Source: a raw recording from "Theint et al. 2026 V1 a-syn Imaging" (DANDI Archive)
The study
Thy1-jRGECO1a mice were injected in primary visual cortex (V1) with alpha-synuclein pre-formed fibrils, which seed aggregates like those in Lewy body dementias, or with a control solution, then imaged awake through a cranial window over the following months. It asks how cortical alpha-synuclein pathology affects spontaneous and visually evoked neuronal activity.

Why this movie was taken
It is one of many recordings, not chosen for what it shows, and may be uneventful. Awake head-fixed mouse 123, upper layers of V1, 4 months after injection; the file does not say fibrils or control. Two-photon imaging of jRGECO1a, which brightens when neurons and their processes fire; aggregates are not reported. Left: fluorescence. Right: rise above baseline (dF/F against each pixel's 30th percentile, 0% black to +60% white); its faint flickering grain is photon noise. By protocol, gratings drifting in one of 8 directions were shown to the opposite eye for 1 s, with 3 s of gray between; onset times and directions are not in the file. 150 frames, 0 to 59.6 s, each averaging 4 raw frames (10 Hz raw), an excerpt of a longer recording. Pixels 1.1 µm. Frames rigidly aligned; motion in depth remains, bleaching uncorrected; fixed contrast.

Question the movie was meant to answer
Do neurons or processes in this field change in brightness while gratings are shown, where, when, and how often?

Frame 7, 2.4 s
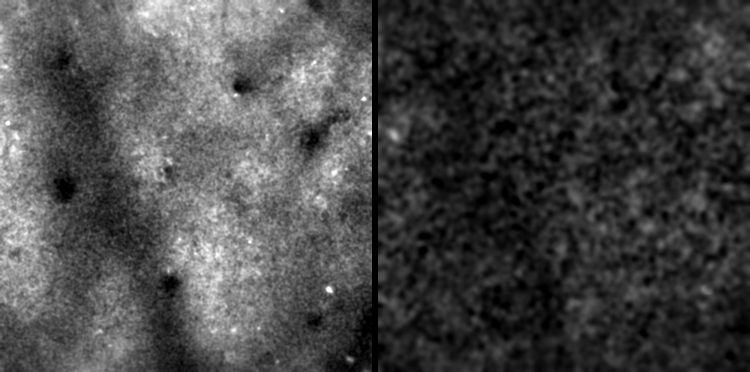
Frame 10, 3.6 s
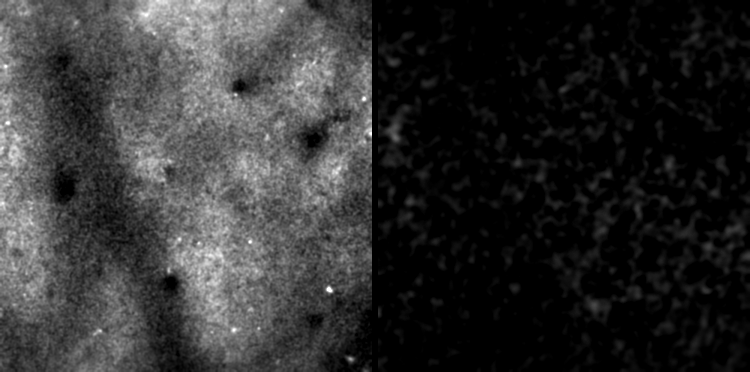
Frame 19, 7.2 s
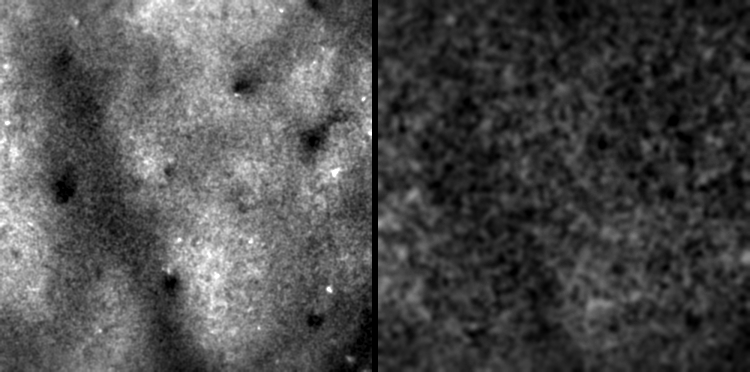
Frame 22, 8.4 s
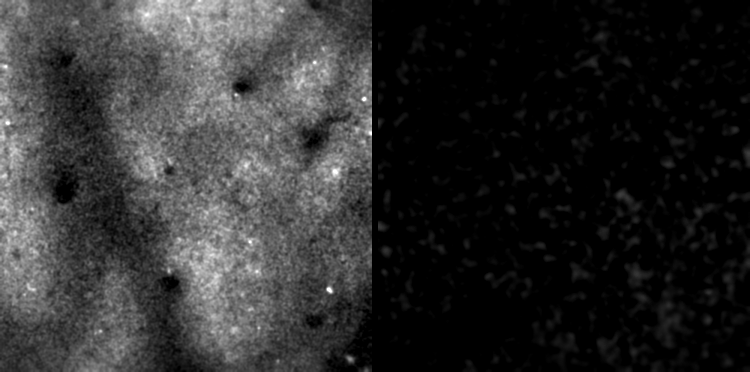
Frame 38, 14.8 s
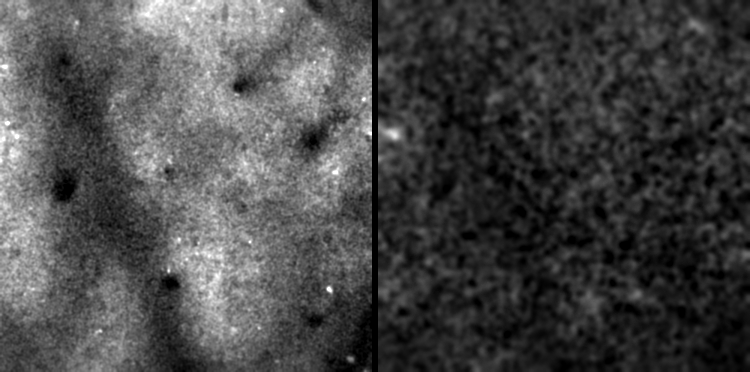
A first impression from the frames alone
A cell body locked to the 4 s cycle but about 2 s out of phase with the neuropil wave. Frames and notes: clear bursts near 0.8, 4.8, 20.4, 44.8, 48.8, 53 and 56.8 s all fall within about 0.8 s of the 4 s cycle, usually when the neuropil is low. The ring with a dark centre and quiet surroundings favours spiking over movement. Inference: counting cycles from 0, it fired in cycles 0, 1, 5, 11, 12, 13 and 14. If the 8 directions ran in a fixed order, cycles 8 and 9 should have repeated 0 and 1, but it stayed silent then. Direction tuning alone therefore does not explain which cycles it chose, and a timing or gray-period signal gated by state fits better. An offset response, feedback or an effect of the animal's reaction all remain possible.

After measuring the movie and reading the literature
One visual-cortex cell probably fires between gratings
One nerve cell in a mouse's visual cortex fired in 7 of 15 four-second stimulus cycles, each time at nearly the same moment, about 1.6 to 2.3 seconds after the surrounding tissue's peak; it probably fires in the gray gap after a grating, as many known cells do, but the stimulus times needed to prove this are not in the file.

What cannot be tested comes first. Stimulus onsets, directions, running and pupil are not in the file, so that this cell fires in the gray gap is an inference, and what selects its cycles is unknown.

What is seen is solid but small: one cell, one movie, 7 of 15 cycles. A ring-shaped soma at the lower edge brightens by 36 to 72%, and all seven peaks fall 0.4-1.2 s into the 4 s cycle. Random shifting of cycles rarely matches this (about p=0.002 after allowing for 35 candidate cells). Against it, if consecutive bursts count as one event, three remain, equally tight in phase but with p=0.07. Motion, focus, fixed spots and the neighbouring cell do not explain it. Averaging and alignment could blur its timing by up to 0.4 s but could not create it; the excerpt could overstate its regularity.

The neuropil follows the same cycle, peaking 2.8-3.2 s in; the ring follows by 1.6-2.3 s, when neuropil is near its mean, not at its trough.

The neuropil wave is present in 4 of 4 grating movies and undetected in 2 of 2 black-screen movies. Of 54 strictly locked cells in the grating movies, 36 peak with the neuropil and 17 fall 1.2-2.8 s later. I therefore take the neuropil peak as the grating's mark, which places the ring's burst about 1.3-1.6 s after the grating ends. In this movie itself only one other cell passes, so the ordinary-onset alternative keeps about 15%. Similar late cells number 3, 9 and 4 in the other grating movies, against 0-1 of 89 and 0 of 5 in black-screen movies; without surround subtraction they fall to 2, 2 and 1 and are weak. The repeat is suggestive.

The reader's argument on direction is conditional. With a fixed order of eight, only 2 of 7 cycle pairs agree, so tuning alone would fail; but no fixed order is stated, and a comparable study chose directions at random (PMC11015011). Burst size did not follow neuropil responses (r=0.24, 0.06), so no state gate is shown either.

Such cells are known. PMC11015011 reports many V1 neurons more active between gratings; PMC4537103 reports late reactivation after brief grating flashes, though its late LFP response was not evident above 200 ms. What is left as new is only the narrow late timing in one cell. The source paper could not be opened, and treatment is unknown. I judge it a sound, ordinary observation.

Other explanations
1) Ordinary onset response (grating really at phase ~0.2-1.2 s): for, burst length fits a 1 s stimulus and no onset record exists, and only 1 other cell in this movie supports the neuropil marker; against, 36 of 54 locked cells over four movies go with the neuropil peak. ~15%. 
2) Chance alignment of spontaneous bursts: for, the last four bursts form one run, and with runs collapsed p=0.07; the cell was picked after the fact; against, same phase after silent gaps of 15.6 and 24.4 s, p~0.002 corrected if cycles are independent. ~7%. 
3) Movement, focus, light leak, display or surround-subtraction artefact: against, raw soma trace shows it, shift <=0.2 px, spots not rising. <3%. 
4) Which cycles it fires in, tuning or state: undecided. If directions ran in a fixed order of 8, only 2 of 7 cycle pairs eight apart agree, so the reader is right that fixed-order tuning alone would fail; but nothing readable states a fixed order, and a random order would allow ordinary tuning. State: burst size does not follow neuropil response of the same (r=0.24) or previous cycle (r=0.06), and no field-wide rise accompanies bursts, so no state gate is shown, though running and pupil are unmeasured.

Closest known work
Nearest: PMC11015011 (opened, passages; Nat Commun 2024): awake mouse V1, calcium imaging, gratings in 8 randomly selected directions for 2 s with 1-5 s blank screen. Neurons more active between stimuli ('interstim') averaged 51 (38%) of offsemble and 45 (16%) of nonparticipant neurons; inhibition by gratings is suggested. Same: cells firing between gratings. Differs: 2 s stimulus, class defined by mean activity; the passages read give no fixed late latency or cycle skipping. Left as new: only the narrow late timing in 7 of 15 cycles of one cell. 
PMC4537103 (opened; PLoS Biol 2015): late V1 reactivation peaking ~0.4-2.0 s after a brief grating flash, orientation selective. Same: delayed firing after a grating. Differs: brief full-field flash; late LFP response not evident above 200 ms, against 1 s here. 
PMC5519560 (opened, passages): neuropil in V1 driven strongly by gratings. Differs: no post-stimulus cells in passages read. 
PMC12369306 (search opening only): rebound after optogenetic activation of inhibitory neurons; possible mechanism only. 
PMC6098074, PMC7092962 (opened by keyword): no relevant match.

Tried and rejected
Gratings starting at 0 mod 4 s of recording time: rejected, neuropil peaks at different absolute phases in the four grating movies. Pooled event histogram: too flat in this movie to show population timing. Second out-of-phase mode in surround-subtracted traces: subtraction can invent anti-phase events, so repeated on raw traces (2, 3, 7 and 0 cells in 750, 749, 993, 278; these contain neuropil), with a joint raw-rise criterion and raw only, where it shrank to 1, 2, 2, 1. Burst size from neuropil of same or previous cycle: no. Co-active cells: none convincing. Raw data handling: 0.4 s averaging gives exactly 10 frames a cycle and blurs latency by up to 0.4 s, but cannot create bursts in one soma; the dF/F panel was not used; the 8-bit ceiling clips only the first burst; the 60 s excerpt limits the count to 15 cycles of a 150 s recording and could overstate regularity.

